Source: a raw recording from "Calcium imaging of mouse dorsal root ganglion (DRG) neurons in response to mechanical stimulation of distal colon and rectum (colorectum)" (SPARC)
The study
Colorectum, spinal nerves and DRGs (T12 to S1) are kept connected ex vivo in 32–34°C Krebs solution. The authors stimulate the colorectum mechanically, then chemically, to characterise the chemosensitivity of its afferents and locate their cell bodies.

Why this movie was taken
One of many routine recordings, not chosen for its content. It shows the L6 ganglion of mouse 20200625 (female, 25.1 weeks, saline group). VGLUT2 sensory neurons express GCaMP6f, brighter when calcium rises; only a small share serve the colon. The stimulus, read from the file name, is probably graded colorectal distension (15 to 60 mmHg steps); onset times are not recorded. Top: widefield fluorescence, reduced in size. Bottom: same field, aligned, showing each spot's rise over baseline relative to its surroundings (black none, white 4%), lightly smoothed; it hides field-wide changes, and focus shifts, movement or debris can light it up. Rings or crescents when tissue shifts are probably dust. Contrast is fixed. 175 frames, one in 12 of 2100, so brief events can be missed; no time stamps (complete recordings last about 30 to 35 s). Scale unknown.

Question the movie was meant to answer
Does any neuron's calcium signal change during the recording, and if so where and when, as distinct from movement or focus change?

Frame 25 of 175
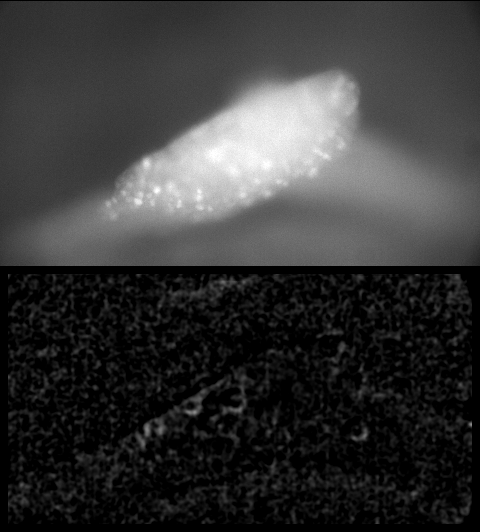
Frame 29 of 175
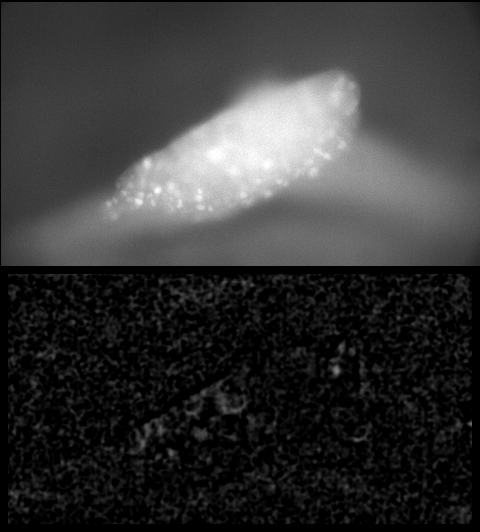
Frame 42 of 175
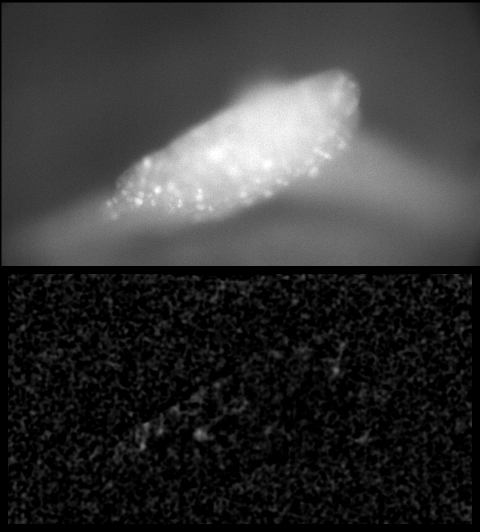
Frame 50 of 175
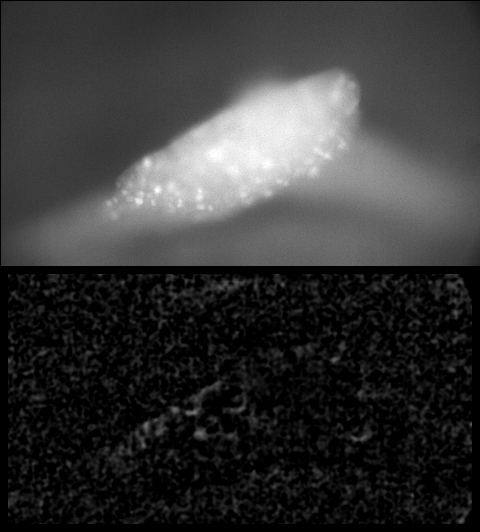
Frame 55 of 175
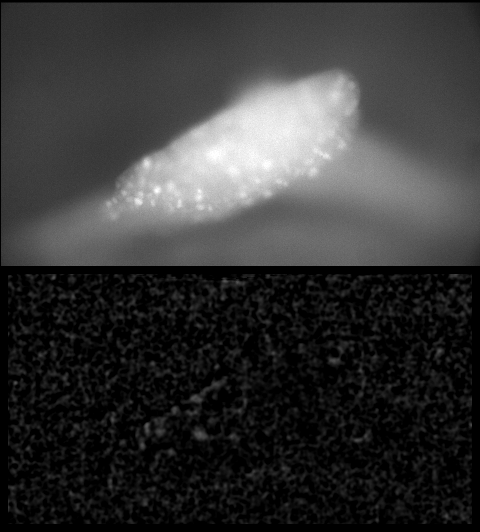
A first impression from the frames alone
Ganglion displacements keep regular time and may record the four distension steps. The notes treat each jerk as unexplained, but their timing is regular. Outward shifts fall near frames 25-28, 56, 88 and 120, and returns near 49, 81, 113 and 145. Returns are 32 frames apart, each hold lasts about 21-25 frames and each gap about 7. At the usual 30-35 s length this is a period of about 5.5-6.4 s with holds of about 4-5 s. No comparable jump occurs before 25 or after 145. Four on-off cycles are what steps of 15, 30, 45 and 60 mmHg would give, and the hold is close to the 5 s steps the summary cites. The shifts (about a quarter, a third, two-thirds and nearly half a soma width) tend to grow but not strictly, so they do not report pressure. Inflation could move the ganglion through nerve, bath or chamber. If so, the missing stimulus onsets can be recovered from the images. The link to distension is inference; the regular timing comes from the noted events.

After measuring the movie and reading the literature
Ganglion shifts four times, likely with bowel distension
A sensory ganglion still attached to the bowel is pulled aside four times for about five seconds each, most likely because the bowel is being inflated in four steps, a movement the authors already report and correct for.

What cannot be tested comes first: no pressure or valve log is supplied, and there is no unstimulated recording of this ganglion. The link to distension is therefore inference, though strong, and the movement is already published.

The deposited movie has been stabilised, so the ganglion looks still to within about half a pixel. A black margin opens and closes along the top and left instead, and dust fixed to the optics moves with it in 4 of 4 distension movies. The margin is thus a fair record of ganglion displacement. Registration made the margin, but would not carry the dust along unless the tissue had moved; keeping one frame in 12 would not create flat holds 25 frames long.

In the main movie the ganglion moves out at about frames 25, 56, 88 and 120 and partly returns at 48, 81, 113 and 145; holds last 23-25 frames and gaps 7-8. At the record's 60 frames per second a 25-frame hold is 5.0 s, the published step length; at the paper's 50 it would be 6 s.

All 4 distension movies measured show four holds, 16 in all, but three are of one ganglion, so this is two ganglia from two mice. Neither of 2 shear movies shows the cycle. They show one slow shift, under about a pixel, beginning near frame 45-55, and come from other mice and ganglia.

Several measurements go against a simple reading. Displacement rises at every step in only one of two ganglia (L2: 1.8, 3.0, 4.4, 6.6 px). In L6 it is 2.8, 5.3, 6.7, 5.6 px, and the fourth hold is below the third in all three recordings, so size is not a pressure gauge. Returns are incomplete, L6 creeps afterwards, and L2 relaxes slowly after its fourth hold. Registration is off by up to about 1.5 px in L2, and two dust patches each disagreed in one phase. One spot brightens by about 2% in holds 2-4 but not 1, as a high-threshold afferent might; it is weak in the second recording and not clear in the third, so it proves little.

Whether the pull comes through nerve, fluid or chamber is untested.

The source paper says distension moves the ganglion by more than 30 micrometres, up to 50 at 60 mmHg, and its Figure 3C caption describes the shifts through a typical distension protocol. I could not view that figure. What is left is practical: in these four movies the margins appear to preserve the missing step times to one or two kept frames.

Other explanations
1. Pump, stage or other cyclic rig movement, about 0.04. Against: exactly four cycles in 4 of 4 distension movies, still before the first, and 0 of 2 shear movies with a cycle. For: no no-stimulus or same-ganglion control; shear movies are other mice, levels and dates.
2. Registration or excerpting artefact, about 0.01. Margins are made by registration, and one frame in 12 was kept. Against: dust moves with the margin in 4 of 4 distension movies, and holds of 22-27 kept frames are far longer than the sampling step. Aliasing of a much faster vibration would not give flat holds. For: registration is imperfect in L2 (residual up to about 1.5 px), and single patches disagreed: the main corner patch in hold 3 (2.7, 2.4 against 3.1, 5.7) and an L2 patch in gap 3.
3. Spontaneous colon contractions, about 0.02. Against: near-identical timing in two mice. I found no statement on muscle relaxants in the recording bath (nifedipine appears only in the 2019 dissection solution).
4. Route, within the distension explanation: nerve traction, bath fluid or chamber. Untested. Displacement is held throughout each step, which suits a sustained load better than a valve jolt.

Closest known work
PMC7991386 (opened): same laboratory, preparation and stimulus; reports ganglion displacement during distension and, by caption, plots it. Left over: reading the missing step times back from the displacement, which I did not find there.
PMC6513768 (opened): earlier L5-S1 preparation with the same 5-s steps; warns that DRG translation must stay within a few microns; no displacement trace found in the passages read.
Searches 23 and 24 found nothing closer in titles and abstracts; those hits were not opened.

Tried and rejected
Tracking the ganglion directly found no cycles, because the file is already stabilised. Dust shift by autocorrelation failed, with minima at the window edge; patch tracking replaced it. A relative-threshold margin measure misread vignetting in the shear movies; the raw edge row was used instead.
Positive control: a 3 / 1.5 px shift injected into the shear movies was recovered at 2.97 / 1.49 and 3.06 / 1.68 px, and by all eight patch tests. Its limit: it moves the whole picture, so it shows the tracker is sensitive but not that those patches hold dust fixed to the camera. For shear, the edge row is therefore the better evidence: it stays one row wide and brightens once, smoothly, as the registration shifts by under about 1 px. So the shear ganglia are not motionless.
Scanning for other neurons gave mostly spots near dust or bright edges that step with position; not counted as calcium. Micrometres not computed: scale unknown.

